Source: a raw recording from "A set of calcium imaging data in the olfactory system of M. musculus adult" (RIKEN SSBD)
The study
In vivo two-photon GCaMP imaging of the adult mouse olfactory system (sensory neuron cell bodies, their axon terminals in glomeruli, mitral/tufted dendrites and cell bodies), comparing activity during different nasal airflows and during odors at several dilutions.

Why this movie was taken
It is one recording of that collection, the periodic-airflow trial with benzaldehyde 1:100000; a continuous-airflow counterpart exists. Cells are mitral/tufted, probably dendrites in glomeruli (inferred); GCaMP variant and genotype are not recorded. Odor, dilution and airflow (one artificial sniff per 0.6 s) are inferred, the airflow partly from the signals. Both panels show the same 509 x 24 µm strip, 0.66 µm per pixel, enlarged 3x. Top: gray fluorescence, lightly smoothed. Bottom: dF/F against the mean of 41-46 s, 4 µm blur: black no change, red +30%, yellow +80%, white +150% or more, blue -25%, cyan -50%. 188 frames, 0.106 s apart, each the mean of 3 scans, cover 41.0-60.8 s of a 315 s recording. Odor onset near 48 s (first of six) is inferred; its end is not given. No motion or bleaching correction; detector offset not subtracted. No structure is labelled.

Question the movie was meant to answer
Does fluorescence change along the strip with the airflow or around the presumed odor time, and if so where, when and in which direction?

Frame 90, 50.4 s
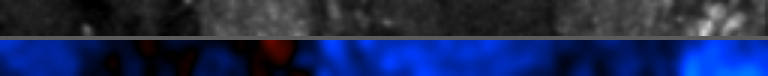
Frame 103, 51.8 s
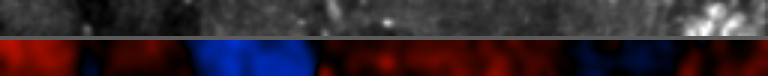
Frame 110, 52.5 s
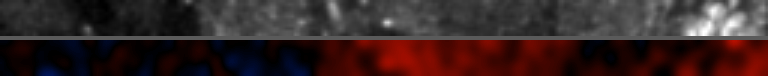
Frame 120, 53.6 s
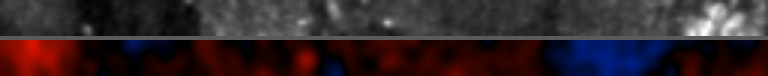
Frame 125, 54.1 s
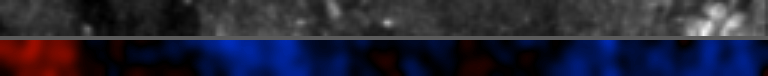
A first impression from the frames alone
One of two strongly excited glomeruli is selectively suppressed, and its sniff-driven calcium is reduced. Frames: after two peaks near 100%, this domain drops to roughly 25–40% below its mean by 51.2–51.7 s, with sharp borders, while neighbours rise and fall around their means. At 51.8 s the middle stretch and end domain are raised but this domain is still low. Troughs stay deep until about 54 s. The late domain was also strongly excited but shows no such deficit. Per the notes, the continuous-airflow trial had a larger response but only about a 15% fall. Inference: part of the deficit is lost sniff-driven input, through adapted or presynaptically inhibited sensory terminals, plus possible intraglomerular inhibition. An odor that briefly cancels one glomerulus's airflow signal would be of interest.

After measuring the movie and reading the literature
After an odor, glomerulus briefly ignores airflow
In one recording, after a brief odor strongly excited one odor-processing unit of a mouse's brain, its calcium signal fell to about half and its response to the next puff of air to about a quarter of normal, then recovered over two to three and a half seconds; a second odor-excited unit lost part of its airflow response, and unexcited regions did not.

Not testable here: presentations 2-6, blanks, stimulus timing and sensory terminals. Everything below rests on one odor event under periodic airflow and one under continuous airflow, in one field.

The strip crosses sharply bordered domains, probably glomeruli filled by mitral/tufted dendrites, that pulse with an artificial sniff every 0.599 s. Near 49.3 s one domain is excited twice (+195%, +178%), then falls without interruption past the moment when its neighbours show their next sniff peak. From 51.06 s its sniff response is 26, 60, 79, 81, 90, 92 and 99% of normal and its mean rises from 0.52 to 1.00; the colour panel gives a faster return (29, 69, 90, 94, 100%). Phase is unchanged.

The fall is confined to the domain's own borders, with lateral shift below 0.1 um inside it. Missed airflow is excluded because end and middle regions keep pulsing. Averaging three scans per frame still samples each sniff about 5.6 times, and the same averaging leaves other regions unchanged, so neither averaging nor excerpting makes the fall. Percent levels depend on the detector offset; rise ratios do not. The excerpt does limit it to the first of six presentations.

The first reader's selectivity does not hold fully. Over three cycles the sniff response is below every one of 16 null triplets in 3 of 4 odor-excited domains (main 0.55, late 0.65, gap 0.81 marginally), not in the end domain (1.00), and in 0 of 5 unexcited regions. Only the main domain also has a clearly lowered mean. The order follows the size of the odor response, but n is four and the late and gap signals are noisy.

Under continuous airflow the main domain responds more strongly yet falls less (-28%, -18%, -11%), and does not fully return. This argues against an indicator undershoot, but also against a simple size rule and against a purely sniff-linked loss. A model removing only sniff gain fits as well as one with an added tonic drop. Cause and site (adapted terminals, presynaptic inhibition, inhibited tufts) are untested.

The nearest paper opened, PMC8059884, reports mitral/tufted suppression often accompanied by reduced glutamate drive; PMC4585128 shows peripheral habituation after 30 s of odor. What I did not find in passages read is a sniff-by-sniff loss and return of the clean-air response after odor excitation. The probable source paper (Iwata et al. 2017, inferred from file names) could not be opened and may plot these traces. This is best kept as a new case of a known kind: post-odor adaptation, seen against an airflow rhythm.

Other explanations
1) Mainly postsynaptic (intraglomerular or granule-cell inhibition, after-hyperpolarization of tufts): 0.35. Untestable here; PMC8059884 argues mildly for loss of glutamate drive.
2) Axial or lateral motion, focus: 0.03. Against: shift <0.1 um inside the domain (0.2 um beside its right edge), edges on anatomical borders, same domain in the second recording.
3) Indicator or calcium-extrusion undershoot: 0.1. Against: a larger peak in continuous airflow is followed by a smaller fall. Not excluded.
4) Missed sniff or lost airflow: excluded for this event; end and middle stretch keep 0.86-1.18 of their rise per cycle.
5) Decaying odor tail flattening the next rises: contributes to the 50.43 s cycle (0.47) and perhaps to the gap and late domains; cannot explain the main domain from 51.06 s on, when the mean is already at its minimum.
6) Lingering benzaldehyde acting as inhibitor or antagonist: 0.1; offset time unknown.
7) True selectivity of this one glomerulus (first reader's version): 0.2. The late and gap domains also lose sniff amplitude; only the lowered mean is unique to the main domain.
8) The residual pulsation may be out-of-focus neuropil; subtraction keeps the first-cycle value at 0.15-0.26.

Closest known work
NEAREST OPENED: PMC8059884 (passages): overtly suppressive M/T calcium responses often co-occur with glutamate falling below baseline, attributed to adapted OSN input, receptor inhibition or less external-tufted drive. Same: glomerular loss of ongoing drive. Left as new: sniff-by-sniff loss and return of the clean-air response after an excitatory odor response, 1 event.
PMC4585128 (opened, passages): 30 s odor reduces M/T-layer odor responses for minutes, nerve-evoked ones not; peripheral. Differs in exposure, test stimulus and time scale.
PMC6597857 (opened, passages): artificial inhalation; clean-air responses in 9.5% of superficial tufted cells, 0 of 89 mitral cells; sparse inhalation-linked suppression.
PMC7378796 (opened, passages): sniff-locking of OSNs and M/T cells; no post-odor loss in passages read.
PMC13116878 (opened, passages): basal glomerular activity depends on airflow; no post-odor loss in passages read.
PMC4672005 (opened, passages): M/T adaptation like a 3x-10x concentration drop.
PMC6397952 (opened, passages): M/T responses depend on the previous sniff's concentration; tests odor, not clean air.
PMC6175855 (opened, passages): single-glomerulus activation; neuropil signal ceased almost at once after the stimulus; no undershoot in passages read.
PMC8275716 (opened, passages): M/T calcium and spikes; excitatory and inhibitory odor responses; no sniff-response loss in passages read.
PMC7335155, PMC5719977 (abstracts only): OSN antagonism; adaptation to background odor.

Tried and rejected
Strict selectivity rejected: the late domain's three-cycle rise (0.65) lies below all 16 of its null triplets; my first report called this within fluctuation, which held only per cycle. It also dips to 0.74 and 0.62 at about 54.3 s without a new odor, and after neuropil subtraction its cycles are too noisy to rank (pre-odor SD 24-37%), so its loss is weaker evidence.
Measurements against the reading: end domain odor-excited yet unchanged (1.00); gap cycles erratic (0.63, 0.99, 0.81, 1.35, 0.68) so marginal; streak beside the main domain lowered in mean (0.88-0.94) but within null for rise; bright bodies lowered in mean (0.90-0.95) with raised rise (1.12). In continuous airflow the end domain also falls (-9%, pre-odor bins within 3%), the late one is -4% then -10% with equal later fluctuations (-8%), and unexcited middle stretches fall -4 to -7%.
Deconvolution and forward models do not separate tonic from phasic loss; fits above tau 0.6 s unstable. Lock-in window at 51.15 s contains the odor tail and is not used. First shift script failed, rerun as a check. Further concentration movie not available.

